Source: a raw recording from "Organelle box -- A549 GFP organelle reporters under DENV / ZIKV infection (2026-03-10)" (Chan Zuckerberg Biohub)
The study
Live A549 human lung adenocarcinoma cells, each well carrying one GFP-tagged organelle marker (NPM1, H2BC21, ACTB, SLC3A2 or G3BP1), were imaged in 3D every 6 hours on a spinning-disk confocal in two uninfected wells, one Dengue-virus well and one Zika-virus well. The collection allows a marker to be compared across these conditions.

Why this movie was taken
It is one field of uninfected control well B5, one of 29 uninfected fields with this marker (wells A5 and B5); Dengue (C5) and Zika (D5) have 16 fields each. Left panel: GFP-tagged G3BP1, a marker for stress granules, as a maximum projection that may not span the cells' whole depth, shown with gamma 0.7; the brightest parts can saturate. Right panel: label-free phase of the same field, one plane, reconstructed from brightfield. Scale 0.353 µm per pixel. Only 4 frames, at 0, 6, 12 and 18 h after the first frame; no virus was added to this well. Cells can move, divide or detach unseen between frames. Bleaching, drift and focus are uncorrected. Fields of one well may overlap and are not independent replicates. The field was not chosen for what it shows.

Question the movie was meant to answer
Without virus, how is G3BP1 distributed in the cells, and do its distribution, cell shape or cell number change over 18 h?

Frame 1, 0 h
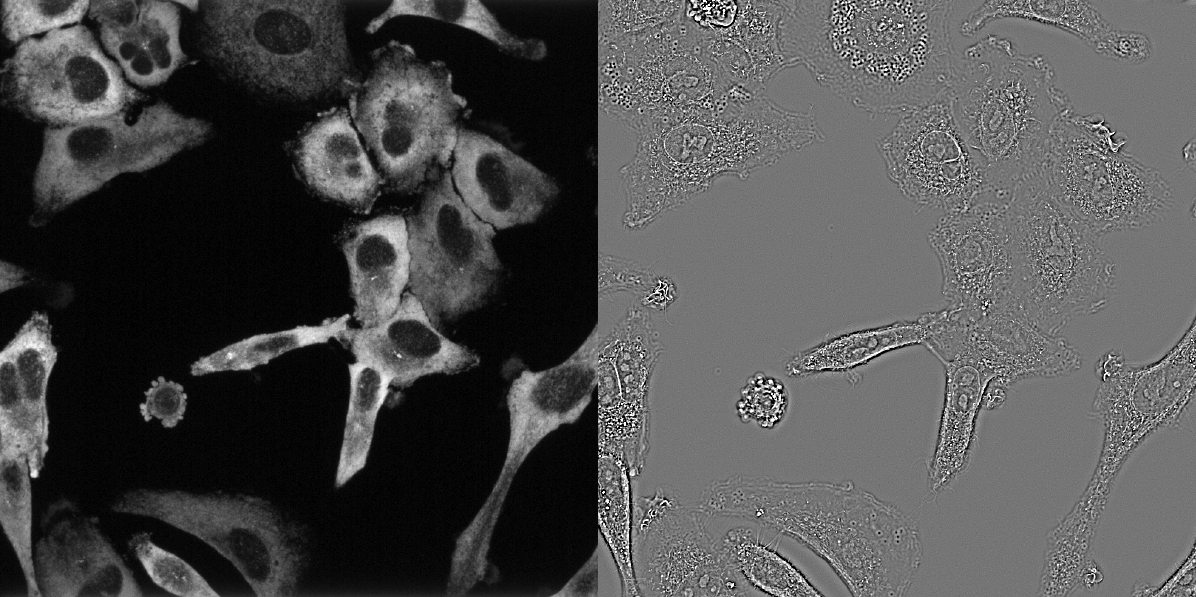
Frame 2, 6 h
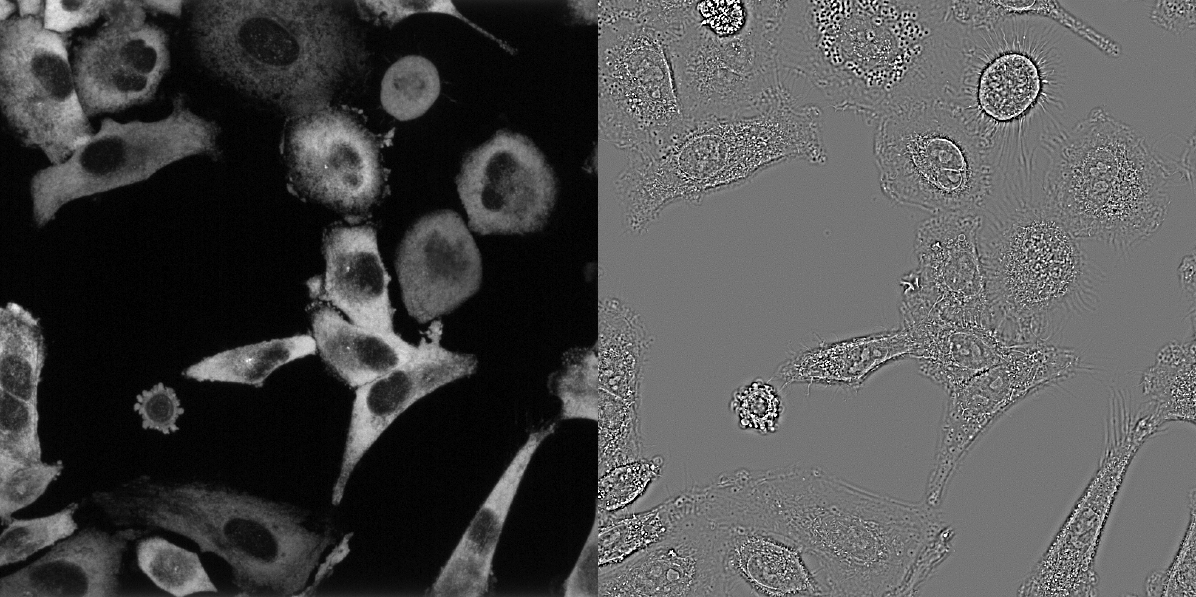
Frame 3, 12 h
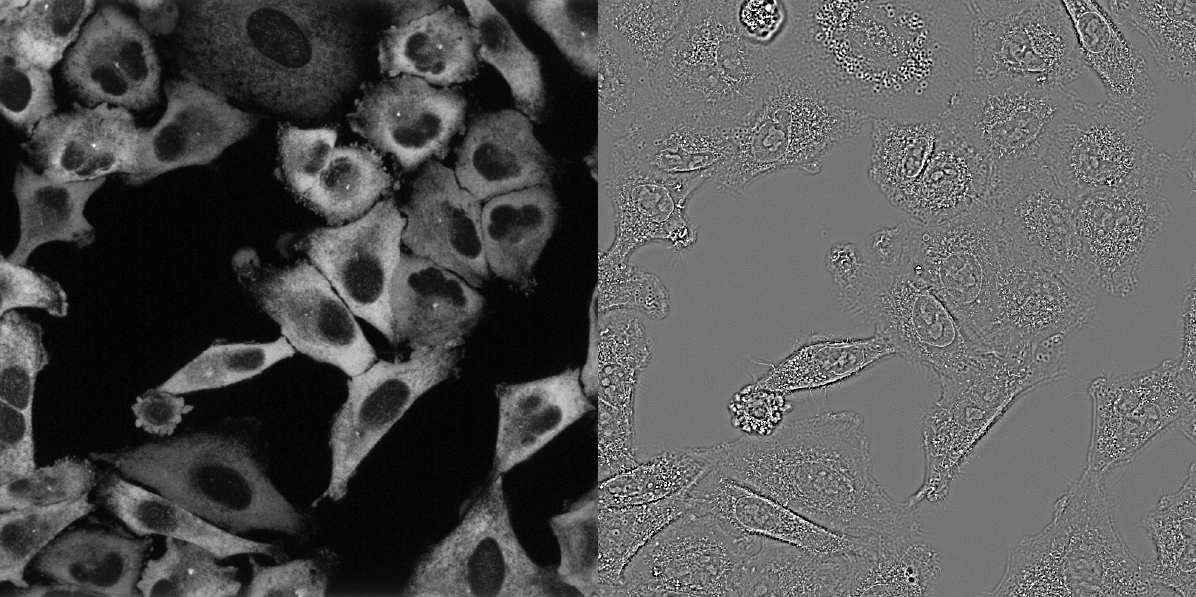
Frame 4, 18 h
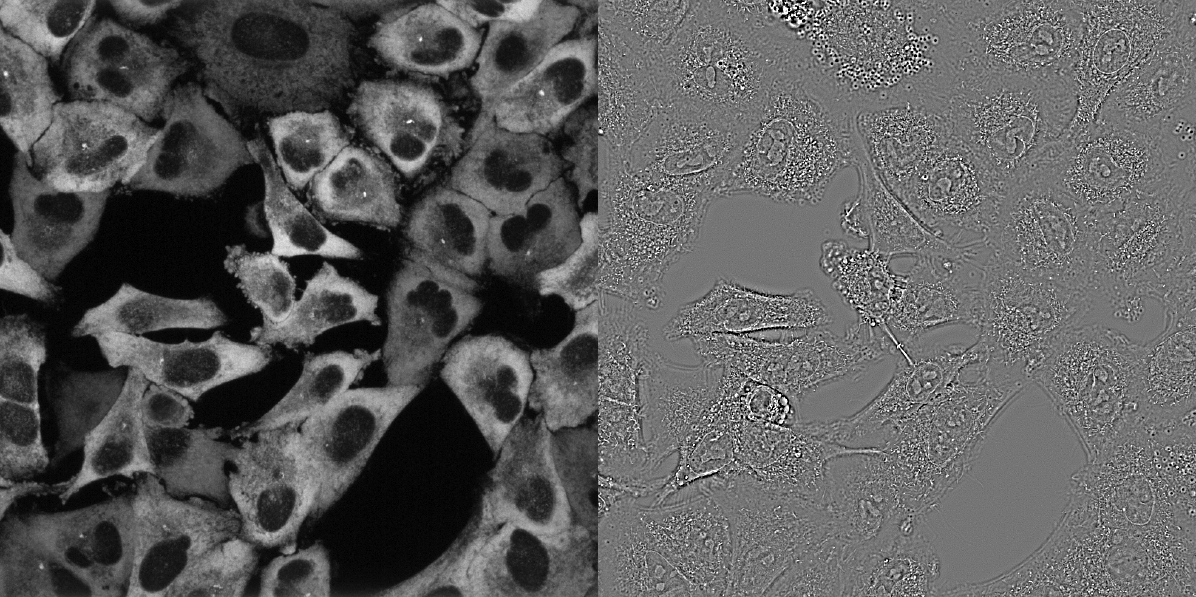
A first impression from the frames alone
One compact G3BP1-channel dot or short rod per cell at the nuclear bay. Frames show: many cells carry a single bright dot, sometimes a short rod, close to the nucleus, while the rest of G3BP1 stays smooth. In several cells it sits in or facing the nuclear concavity, and each of several presumed sisters has its own. Established: stress granules are usually multiple and scattered, whereas the nuclear bay commonly holds the centrosome and Golgi, and misfolded protein can gather there. Inference: the position suggests a pericentrosomal body (reporter aggregate, aggresome-like body, or G3BP1 at the centrosome or cilium base) more than a canonical stress granule. An autofluorescent lysosome is a live alternative. It matters for screening, because a spot counter could score these as granules in uninfected cells.

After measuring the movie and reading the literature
Uninfected cells carry one bright dot near nucleus
In about one in six observations of uninfected lung cells (58 dots in 369), a bright micrometre-sized speck sits in the G3BP1-GFP channel, usually beside the nucleus, but the movies cannot tell whether it is G3BP1 protein, and they do not show that it is at the centrosome.

The controls that would decide what this is, untagged A549 and a centrosome or lysosome stain, are not in the dataset movies available. What follows is a description with an untested cause.

G3BP1 is a cytoplasmic RNA-binding protein that builds scattered stress granules when translation is blocked (established knowledge). In these uninfected A549 cells it is mostly smooth, but some cells carry a conspicuous speck, dot, rod or close doublet of about 1-2.5 µm, beside the nucleus. I counted 58 strong dots in 369 nucleus observations from four control fields, 16%; another field of the same well has only 3 in 87. 'Many cells' holds for about a quarter of nuclei in this field.

Of 57 positive nuclei, 56 had one dot. Since few nuclei are positive, mostly singles are expected by chance (about 5 pairs expected, 1 seen), and the detector hides close pairs, so 'one per cell' is only weakly supported. Faint dots are missed (57% recall at moderate amplitude).

Dots are closer to nuclei than chance: 47 of 58 within 5 µm, against 50% of synthetic spots. Ten of 48 near dots lie in the nuclear bay, more than the 2 expected, but 38 do not. The centrosome-Golgi region is a reasonable inference, not a finding. The fraction positive goes 11, 15, 17, 18% over time in the pooled fields, mostly reflecting more cells overall; the small rise was not tested.

Infected wells show many scattered granules with the same reporter, 42% within 5 µm of nuclei at 18 h, so the control dots look different, and a spot counter could score them.

Brightness does not follow diffuse GFP (rho -0.03, P=0.80), and two mitotic-looking cells show no pole dots. Both mildly favour an autofluorescent lysosome or an aggregate/autolysosome over centrosomal G3BP1. Both are weak: peaks saturate, and the maximum projection may miss poles, merge dots or shift apparent position. Phase was mixed (P=0.12 and 0.02).

The record has no paper. The nearest opened paper uses A549 G3BP1-GFP knock-in cells for induced granules, with no such dot in the passages read; virus-induced clusters at the A549 MTOC are published. Searches found no report of G3BP1 at the interphase centrosome, but lysosome and P-body searches were refused. The dot is real, probably ordinary, and useful mainly as a screening caution.

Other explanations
1. G3BP1 at the interphase centrosome, satellites or cilium base (about 12%). Needs co-stain: not run. For: juxtanuclear, some doublets or rods. Against: no pole dots in the 2 clear mitotic-looking cells viewed enlarged (poles may lie outside the projection), 311 or so of 369 nucleus observations without a strong dot, no scaling with GFP.
2. Small basal stress or RNA granule (about 18%). Needs cycloheximide or RNA-granule stain: not run. For: G3BP1 is a granule protein, and singles at low occupancy are compatible with chance. Against: infected-well granules at 18 h are numerous and only 42% lie within 5 µm of a nucleus.
3. Noise, edge or display artefact (about 5%). For: loose detectors caught many edges; gamma and saturation exaggerate brightness. Against: inverted control, repeats in other movies, shapes on inspection.
4. Virus spill-over (below 5%). Against: control wells, dots already at 0 h.
Remaining few per cent: other.
Projection: the maximum projection may not span the cell, so it can hide dots or poles, merge two dots into one, and place a dot above the nucleus beside it; I excluded on-nucleus dots. It could alter number and apparent distance, but is unlikely to create multi-pixel bodies this bright.

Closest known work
Nearest opened: PMC12978184 (passages read), A549 G3BP1-GFP knock-in cells. Same cell type and protein; it treats chemically induced stress granules, and no retrieved passage mentions a juxtanuclear dot in untreated cells (figures not viewed, so they may show it). Left as new: only the count and placement of an unidentified dot in unstressed cells.
PMC13288479 (passages read): WNV and ZIKV form aggresome-like clusters at the MTOC of A549; G3BP1 granules in about 30% of WNV-infected cells. Same cells and region, but virus-induced clusters; ubiquitin low and diffuse in mock cells.
PMC9033585 (passages read): aggresome assembly at the centrosome, mainly after proteasome inhibition in RPE-1; no G3BP, A549 or stress-granule passage returned.
PMC8650133 (opened by term): satellite review; no match for G3BP, stress granule, RNA-binding or P-body.
PMC11185092, PMC6826007 (not opened; search text only): other endogenous G3BP1-GFP reporters.
Searches on G3BP1 with centrosome, cilium or satellites returned no report. Searches on lysosomes and P-bodies were refused at the limit, so the negative is incomplete.

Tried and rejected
First detector: 783 hits in main frame 4, mostly texture. Detectors of checks: the first circled cell and nuclear edges, the second lost most nuclei. A check still includes edge hits, so its amplitude-GFP correlation (-0.29, n=328) is reported but not used. Phase as a granule indicator: mixed (P=0.12 absolute, 0.02 signed). Proportional scaling with diffuse GFP: not found. Cells were not tracked; sister inheritance rests on viewing only. My earlier wording that the fraction is steady was too strong: pooled it goes 11, 15, 17, 18%, untested.

